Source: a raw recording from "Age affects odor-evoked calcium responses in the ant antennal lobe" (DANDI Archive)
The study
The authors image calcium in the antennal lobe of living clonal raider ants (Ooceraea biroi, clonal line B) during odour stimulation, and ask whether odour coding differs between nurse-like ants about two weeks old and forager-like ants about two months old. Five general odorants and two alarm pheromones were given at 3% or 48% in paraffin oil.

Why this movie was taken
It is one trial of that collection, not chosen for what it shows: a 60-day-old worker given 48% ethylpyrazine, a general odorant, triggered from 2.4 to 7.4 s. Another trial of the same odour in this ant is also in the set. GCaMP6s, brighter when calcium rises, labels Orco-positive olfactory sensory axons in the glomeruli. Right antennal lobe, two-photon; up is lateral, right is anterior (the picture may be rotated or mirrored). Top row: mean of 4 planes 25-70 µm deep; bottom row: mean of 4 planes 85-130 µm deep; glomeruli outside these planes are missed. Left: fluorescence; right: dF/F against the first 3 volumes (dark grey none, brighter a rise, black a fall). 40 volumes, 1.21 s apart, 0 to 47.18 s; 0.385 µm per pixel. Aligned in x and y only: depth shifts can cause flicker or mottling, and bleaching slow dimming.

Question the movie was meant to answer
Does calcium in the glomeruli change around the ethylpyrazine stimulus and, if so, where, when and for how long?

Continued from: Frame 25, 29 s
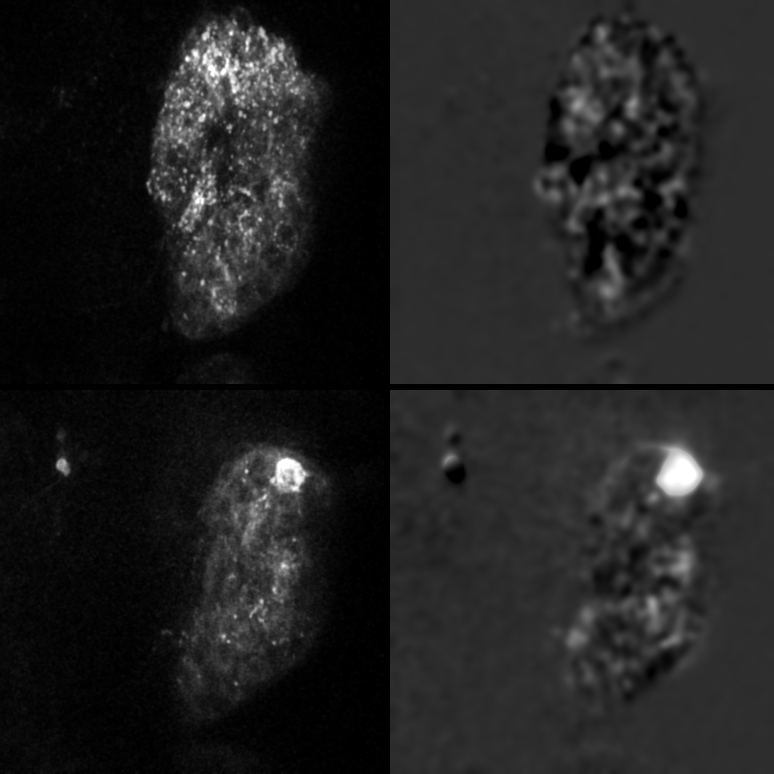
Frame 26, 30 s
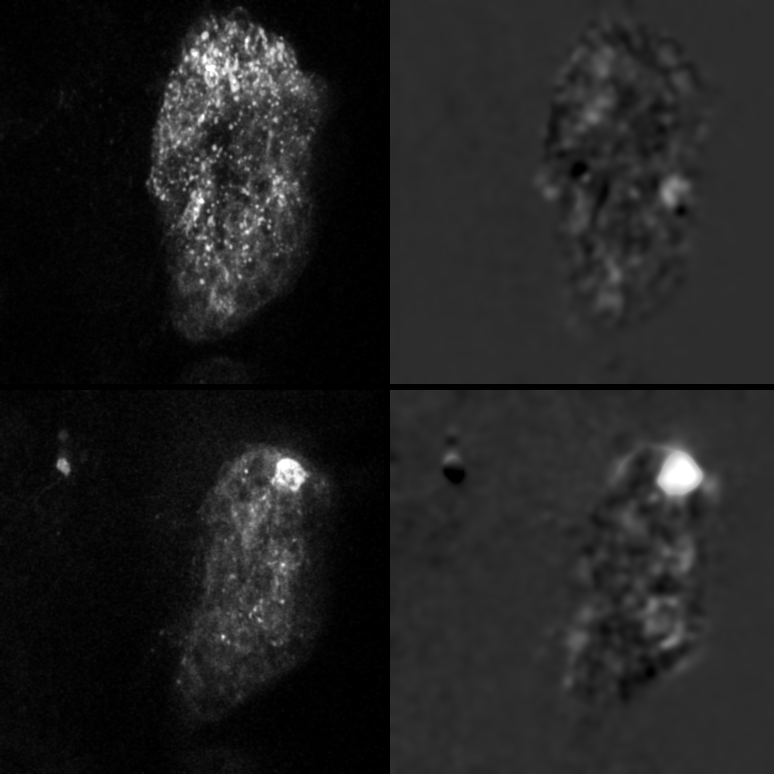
The anterolateral glomerulus still holds strong calcium in its sensory terminals about 23 s after the trigger ended, with its bright rim and the extent of its dF/F almost unchanged.

The superficial neuropil has meanwhile returned close to its baseline position: most mottling collapses within one volume and the posterior axon bundle fades. With that cleared, the superficial anterior patch stands out again as a compact, glomerulus-sized rise, as it did when mottling was weak at 18 and 21-22 s. Its repeated return favours a weak, lasting input there, although the dark spot on its medial side leaves some lateral displacement possible.

The deep tissue has not settled equally, since the posterior body keeps its dark edge and mottling persists, again suggesting that the two depths move differently. The deep anterior puncta now form a ring, resembling the one seen before odour onset, so it is probably motion. The thin lateral line becomes a faint arc around the territory posterior to the active glomerulus, which fits a displaced margin better than a single axon.

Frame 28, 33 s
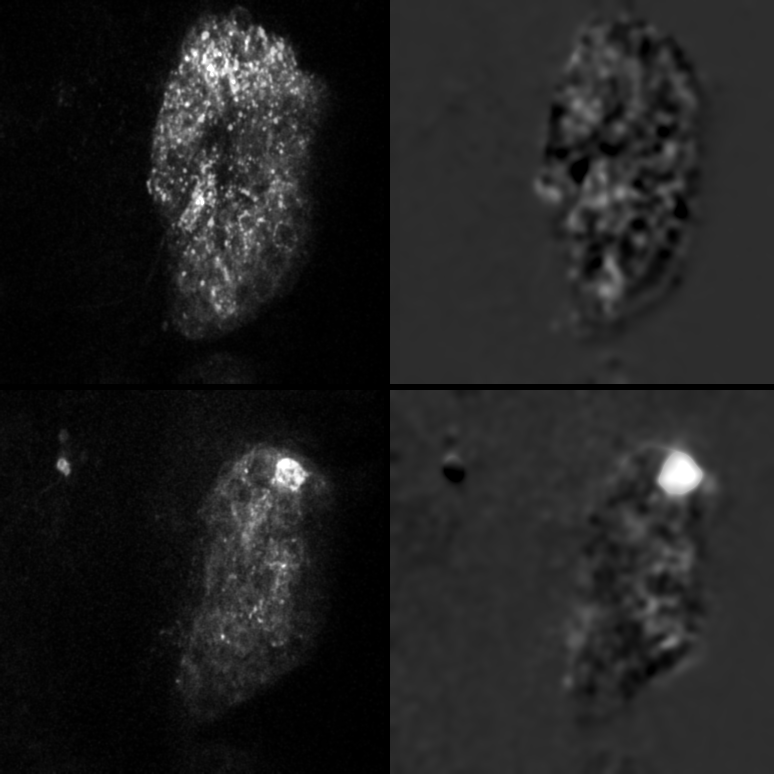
The anterolateral glomerulus still holds strong calcium in its sensory terminals about 25 s after the trigger ended, and its bright rim and dF/F barely change as the brain moves again.

The two depths move one after the other. At 31 s the superficial neuropil stays settled while deep mottling strengthens and the posterior body regains paired edges. At 33 s the deep tissue returns nearly to its 30 s state, while sharp rises and falls break out across the superficial neuropil. One brief movement could do this if planes are scanned from superficial to deep, so the apparent tilt may partly be timing. The deep anterior ring breaks into streaks and fades, again following movement.

The superficial anterior patch holds through 31 s and is then mostly lost in the mottling. The medial superficial patch stays smoothly raised by about 15% at 31 s, despite little mottling, and doubles when the brain shifts at 33 s, so most of it follows movement while slow drift or weak input could explain the rest.

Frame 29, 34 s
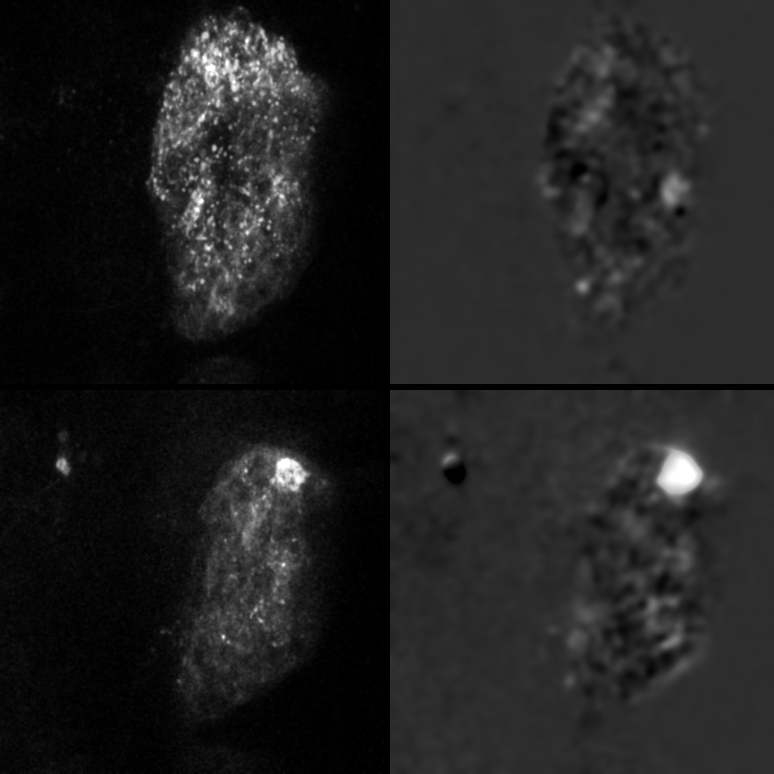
The anterolateral glomerulus still holds strong calcium in its sensory terminals about 26 s after the trigger ended. Its beaded rim and dF/F barely change, so there is still no clear shut-off.

The superficial neuropil settles within this one volume: most sharp rises and falls collapse and the posterior axon bundle becomes less distinct. The superficial anterior patch reappears as a compact, glomerulus-sized rise in the same place as at 30-31 s. Its return whenever motion subsides again favours a weak, lasting input, but the dark spot on its medial side also recurs, so a small lasting displacement of bright axons could still produce the pair. The medial superficial patch is reduced to faint smudges and one small punctum, a weaker case than its smooth rise at 31 s suggested.

In the deep tissue, mottling persists and the posterior body regains paired edges, so the depths are again out of step, consistent with brief movements caught partway through a volume.

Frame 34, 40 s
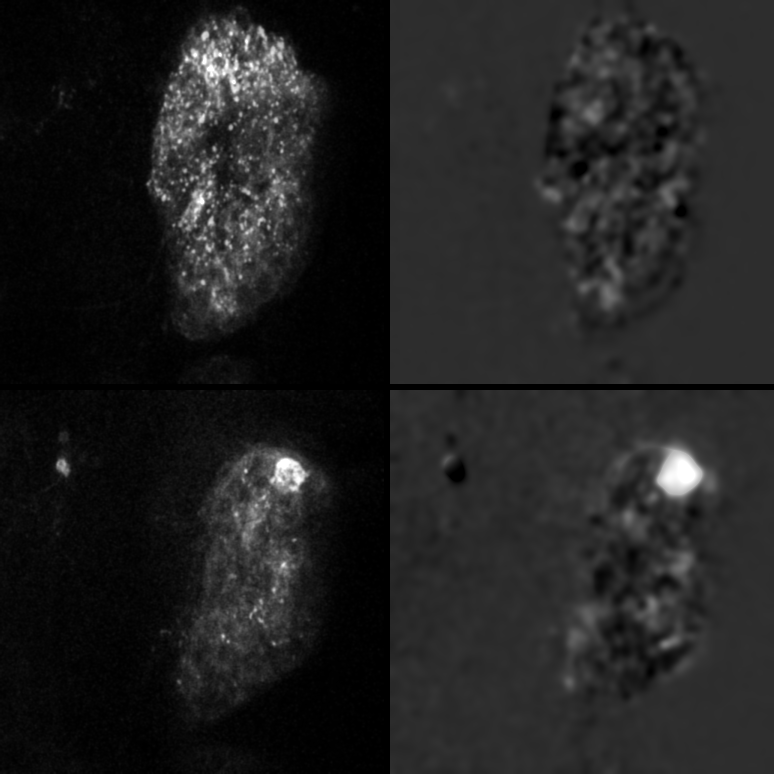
The anterolateral glomerulus still holds strong calcium in its sensory terminals about 32 s after the trigger ended, but its plateau may be starting to ease. At its centre fluorescence slips about 5% between 34 and 39 s, in volumes when the superficial tissue is quiet, then partly recovers as the brain shifts at 40 s. The change is small and the whole lobe dims by about 1% over the same volumes, so slowly clearing vapour, receptor adaptation, drift or some bleaching could all contribute.

The superficial neuropil jumps at 35 s, settles for three volumes, then jumps again at 40 s into nearly the same pattern, so the brain does seem to revisit a preferred displaced position there. The anterior patch stands about 50% above baseline in all three settled volumes and falls to about 20% in both jumps, always beside its dark spot. When the brain was similarly displaced before the response began, at 2-4 s, this site was darker than baseline. It is therefore raised in both positions compared with before, which favours weak, lasting sensory input, although slow displacement of bright axons is not ruled out. The posterolateral patch holds about 30% in every volume.

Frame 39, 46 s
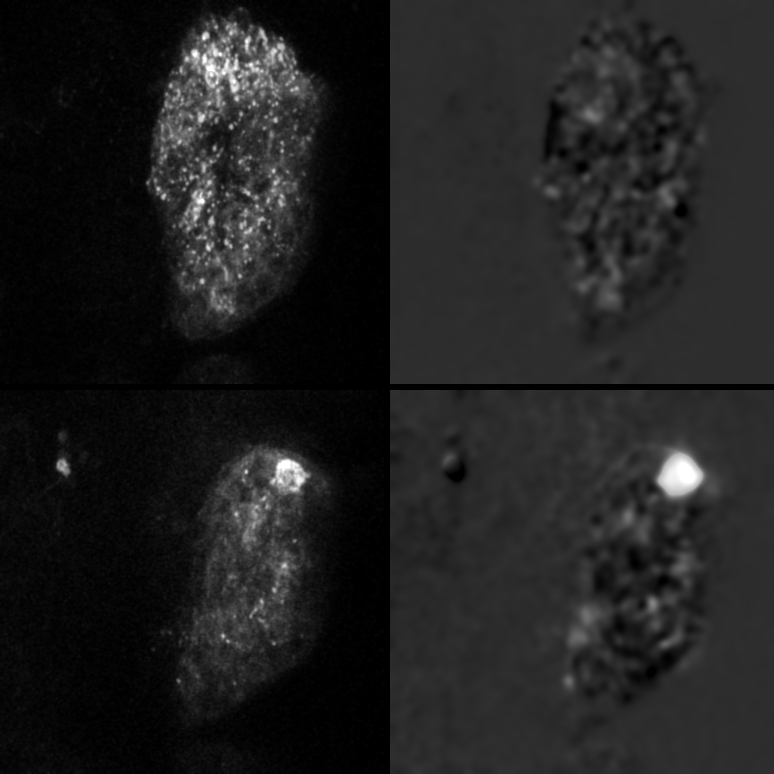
The anterolateral glomerulus still holds strong calcium in its sensory terminals nearly 39 s after the trigger ended. Its dF/F core remains near the top of the display range through all five new volumes. Its fluorescence ends about 6% below its 41 s level, roughly half of which the whole deep lobe shares, so any easing is slight and there is no clear decay. With the recording almost over, the response has lasted far longer than the odour pulse. Vapour lingering around the antenna, or odorant clearing slowly from the sensilla after this strong dose, probably keeps the axons firing, though slow calcium clearance in the terminals could contribute.

The superficial neuropil settles by 42 s, jumps again at 44-45 s, then largely settles. The anterior patch is compact at 42 s, breaks up with the jump and returns only weakly, still beside its dark spot, so it is either fading or drifting out of the planes. The posterolateral patch keeps its rise of about 30% through the jump, and the medial patch persists but sharpens with movement. No second glomerulus matches the anterolateral one.

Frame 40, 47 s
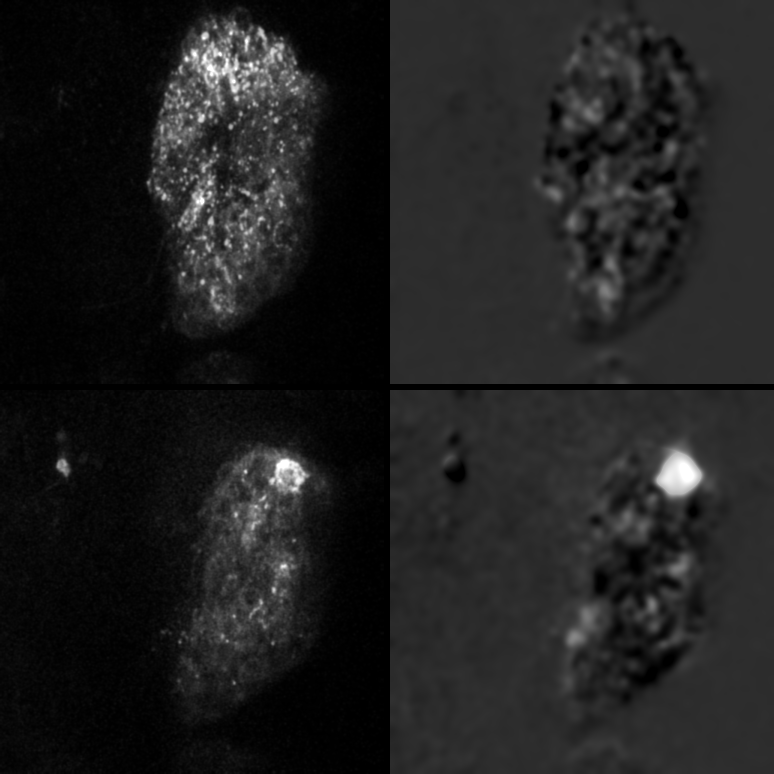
The anterolateral glomerulus still holds strong calcium in its sensory terminals as the recording ends, about 40 s after the trigger stopped. Its centre is dimmer than one volume earlier, but averaged over the whole glomerulus the signal falls only 1-2%, as the rest of the deep lobe does. With the brain moving again, re-sectioning explains this better than decay. The recording never captures recovery.

Sharp rises and falls return across the superficial neuropil. The medial patch brightens with them and the anterior patch drops to baseline beside its persistent dark spot, while the posterolateral patch keeps about a 25% rise.

The answer is one strong calcium rise in these planes, starting 2.4-3.6 s after the trigger and lasting at least 41 s, with weaker superficial rises that began in the same seconds. The same glomerulus also responds in this ant's other ethylpyrazine trial, again staying high to the end, but not when the ant is given 4-methyl-3-heptanone. That ties the response to this odour rather than to air flow or movement, although no solvent-only trial was available.

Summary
Olfactory sensory axons carry odour signals from the antenna into antennal-lobe glomeruli, and GCaMP6s in those axons reports calcium entering their terminals, the lobe's input. At 0 s no glomerulus stood out. Around 2-4 s varicosities traded places and back, as brain movement would produce. Between 4.8 and 6.0 s, terminals of one anterolateral glomerulus in the deep planes began to fill with calcium. The signal roughly tripled at its centre by 8 s, kept growing after the trigger ended at 7.4 s, and levelled off at about 15 s. Its beaded rim remained through large tissue movements at 25-29, 33 and 47 s, so motion cannot explain it. It eased by only a few per cent late in the recording, much of which the whole lobe shared, and recovery was never seen. Lingering odour or prolonged receptor activation probably sustained firing, although slow calcium clearance could contribute. Weaker rises appeared in the superficial planes at the same time: a steady one of about 30% posterolateral to the lobe's dark centre, and one of up to about 50% near the anterior edge that faded whenever the brain shifted. Other changes mostly followed movement.

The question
Mostly answered. Calcium clearly rises after the trigger in one anterolateral glomerulus of the deep planes. It is absent at 0 s and not yet clear at 5 s, strong by 8 s, at its plateau from about 15 s, and still strong at 27, 33 and 47 s. Onset falls 2.4-3.6 s after the trigger, including any vapour delivery delay. The response lasts at least 41 s, but its full duration is unknown because the recording ends first. The ant's other ethylpyrazine trial shows the same glomerulus rising at about the same delay and staying high to the end, and two other ants given this odour show a similar, lasting anterolateral response. The same ant given 4-methyl-3-heptanone activates a different glomerulus, farther medially on the anterior edge, and not this one. The response is therefore tied to ethylpyrazine, although no solvent-only trial was available. The posterolateral superficial patch also rises in the repeat trial and not with 4-methyl-3-heptanone, so it is a probable weak second response. The superficial anterior patch is a possible one. Glomeruli outside these planes are missed.

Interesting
1. Terminal calcium outlasts the trigger by about 40 s. In fly sensory axons most glomeruli return to baseline within a 20 s recording after the odour ends (PMC5960692), so this is long. Odour may linger at the antenna or in the sensilla, or the receptor may switch off slowly. Persistence is certain and recurs across trials and ants; its cause is not known. Measuring vapour with a photoionisation detector while recording from sensilla, at 3% and 48% and for longer, would separate these.

2. Active terminals form a bright, beaded rim around a darker centre, with some variation as the tissue moves. In honeybees, axons from one class of sensilla keep mainly to the outer part of each glomerulus (PMC4148592), leaving the core to other neurites, and the same may hold here. I am fairly sure of the rim and unsure of its meaning. High-resolution stacks with presynaptic and projection-neuron labels would test it.

3. Even this strong dose gives only one strongly responding glomerulus in these planes, with one probable and one possible weak response beside it. Ethylpyrazine may recruit very few receptor types, but movement hides weak input, and the repeat trial also shows a moderate rise farther medially on the deep anterior edge, where this trial mostly shows motion. I am moderately sure of sparseness here, not lobe-wide. Whole-lobe, depth-corrected imaging over repeated trials with solvent controls would test it.

